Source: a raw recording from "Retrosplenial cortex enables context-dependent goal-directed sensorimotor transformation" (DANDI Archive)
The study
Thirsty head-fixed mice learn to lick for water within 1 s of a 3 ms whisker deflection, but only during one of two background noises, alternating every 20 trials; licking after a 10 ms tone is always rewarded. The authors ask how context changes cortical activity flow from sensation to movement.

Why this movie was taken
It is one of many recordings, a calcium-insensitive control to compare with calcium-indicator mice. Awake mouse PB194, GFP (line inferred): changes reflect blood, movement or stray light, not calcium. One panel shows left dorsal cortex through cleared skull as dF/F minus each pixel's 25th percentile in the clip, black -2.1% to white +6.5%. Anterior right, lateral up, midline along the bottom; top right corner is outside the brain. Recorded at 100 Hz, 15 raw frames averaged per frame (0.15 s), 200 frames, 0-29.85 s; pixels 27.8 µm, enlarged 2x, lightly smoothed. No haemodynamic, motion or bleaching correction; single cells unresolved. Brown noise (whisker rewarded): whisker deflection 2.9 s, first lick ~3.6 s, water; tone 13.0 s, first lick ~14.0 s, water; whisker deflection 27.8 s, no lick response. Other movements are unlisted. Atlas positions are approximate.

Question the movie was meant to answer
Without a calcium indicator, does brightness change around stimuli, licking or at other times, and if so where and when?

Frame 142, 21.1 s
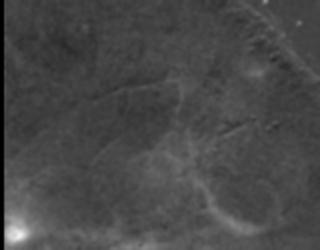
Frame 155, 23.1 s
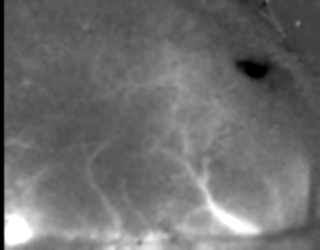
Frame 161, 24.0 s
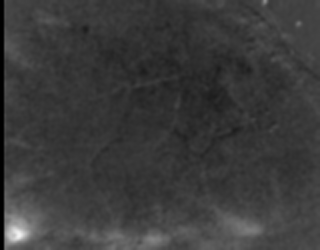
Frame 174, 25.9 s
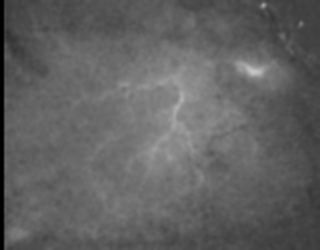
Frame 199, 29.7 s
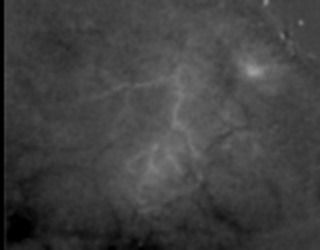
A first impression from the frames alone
A full-size venous emptying occurs without arterial filling, so the two steps can be separated. Frames: between 22.8 and 23.1 s the medial veins and posterior-medial corner saturate and the anterolateral spot turns black, with much the same layout and strength as after the tone at 13.2-13.5 s. The corner stays saturated to 23.9 s. After the tone a thick black arterial tree formed within about 2 s. Here the tissue only dims, and at 24.0-24.6 s the tree is still faintly bright. The jump near 20.9 s was followed only by a weak central patch near 22.1 s. Inference: emptied veins making room for arterial blood is not sufficient to produce arterial filling. Licking, reward or cue arousal probably adds the arterial part, or the arteries were in a refractory or constricted state.

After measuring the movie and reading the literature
Vein emptying without the usual artery filling
In one mouse without a calcium sensor, the large midline veins brightened abruptly at 23.1 s, as if emptied of blood, in the same pattern and at nearly the same strength as around two rewarded licks, but the dark artery pattern that followed those licks within about two seconds did not appear; the cause was not tested.

First, the limits. The tests that would settle the cause (lick trace, face video, reflectance, all jumps of the session) could not be run, and those I could run on subsets do not separate movement from licking.

Around rewarded licks, mice with a calcium-insensitive protein show two steps: midline veins and the posterior corner flash bright, consistent with less absorbing blood, then within about two seconds a dark tree spreads from the artery side, consistent with arterial filling. The question was whether the event at 23.1 s shows the first without the second.

It does. Its jump map correlates 0.98 with both licked jumps in the clip and on unclipped vein pixels measures 4.6% against 4.8 and 5.0%. The tree changes by 0.26%, within quiet fluctuation, against 1.12 and 1.48%, and no filling follows to about three seconds. Percentile subtraction, frame averaging or clipping would not create this contrast; uncorrected motion could contribute to the vein step.

How general is it? Of six large uncued jumps in three mice, two lacked a tree, three were small to intermediate and one was full; all five licked jumps had trees. The second treeless case, in PB192, is imperfect: a less similar jump pattern and a tree not yet recovered. The full one, in PB193, came without cue or reward, so neither is required. 'Unlicked' is not established either: intervals holding uncued jumps last 12.1-16.8 s, others 7.9-10.1 s, as if spontaneous licks had postponed trials under the task's lick-free rule.

Over eleven hand-picked jumps, tree depth follows image embossing (rho 0.76) and jump duration (0.65), not jump height (0.17), and the first two survive within-mouse permutation. But no predictor is significant among uncued jumps alone, embossing shows no relation among licked jumps alone, and licking predicts depth at least as well within mice (0.90). I therefore give about even odds to a graded movement account, with an added licking or reward drive the main rival.

Most of this is known. Eyre and colleagues found that the early draining-vein fall does not scale with locomotion size while arterial blood does (PMC11931294); Gao and Drew found constricting dural and dilating pial vessels (PMC4181491). I found no mention of these dynamics in the parts of the source paper searched. What is left as new is one clear single-event separation in a licking task, and a caution that uncorrected widefield brightness carries two behaviour-linked signals that need not travel together.

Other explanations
1) Licking or reward adds the arterial part (first reader's idea, graded form), 0.3. For: within-mouse rank association 0.90, p=0.009; every licked jump in 3 clips gave a tree. Against: PB193's unrewarded, uncued jump gave -1.55%; pooled, licked versus uncued is not significant (Mann-Whitney p=0.08). Cue and reward are therefore not REQUIRED (1 counterexample); a lick there cannot be excluded, so a strict licking requirement stays possible.
2) An unlisted spontaneous lick occurred at 23.1 s, 0.4, compatible with other accounts; if true it weakens rival 1. For: trials need a lick-free final 2-5 s of a 6-10 s interval; GFP intervals with large uncued jumps last 14.8, 14.6, 12.1 and 16.8 s, without them 10.1, 9.4, 8.1, 8.2 and 7.9 s. Indirect; no lick trace.
3) Starting arterial state, refractory or already filled, 0.1. For: pre-event tree level tracks depth (rho 0.58, p=0.06; within PB192 0.90, p=0.04), so it may explain the PB192 event. Against for 23.1 s: starting level 0.15 against 0.13 before the tone.
4) The step is tissue, light or focus movement rather than venous emptying, 0.15. For: it switches within 0.15 s together with the spot and skull edge; no motion correction. Against: sharply venous layout.
5) Missed late filling: rejected to about +3 s.

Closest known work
Nearest: PMC11931294 (opened; abstract, passages, results 3.1-3.4 and part of discussion). Same: awake head-fixed mice, early blood fall in large draining veins near the sagittal sinus before arterial increase; vein fall independent of movement size (p=0.98) while the arterial rise scales with it; 2,343 locomotion events. Differs: treadmill, HbT spectroscopy, small window, averages. Left as new: one event in which the vein step is full-size and the artery step unmeasurable, in a licking task, over most of a hemisphere.
PMC4181491 (opened): dural vessels mostly constrict, pial vessels dilate during locomotion.
PMC8802326 (opened at passages): fidgets and twitches drive blood volume; veins and arterioles respond differently when normal heart-rate changes are blocked.
PMC12119086 (opened at passages): GFP changes from haemodynamic occlusion; licking and chewing move the brain.
PMC6893036 (abstract opening only): oxygenation during locomotion.

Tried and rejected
The first tree mask included the anterolateral spot, which blackens with each jump; it was removed. Clipping as cause of equal vein strength: rejected on unclipped pixels, and black clipping of the tree works against the finding. Hidden late filling: rejected by two measures that both detect the licked trees. Fixed delay from lick: not supported (0.10 to 1.25 s). Automatic jump detection also picked up slow or minor rises, so 11 events were set by hand after viewing. PB192 null: no quiet windows.
Processing: subtracting each pixel's 25th percentile only adds a constant per pixel and cannot make or erase a step. Averaging 15 frames and 0.8 px smoothing hide order under 0.15 s and blur motion, but cannot remove a tree lasting over a second. The 30 s excerpt limits the count. Uncorrected motion can contribute to the step. Not runnable here: lick trace, face video, raw frames, reflectance, whole-session jump count.

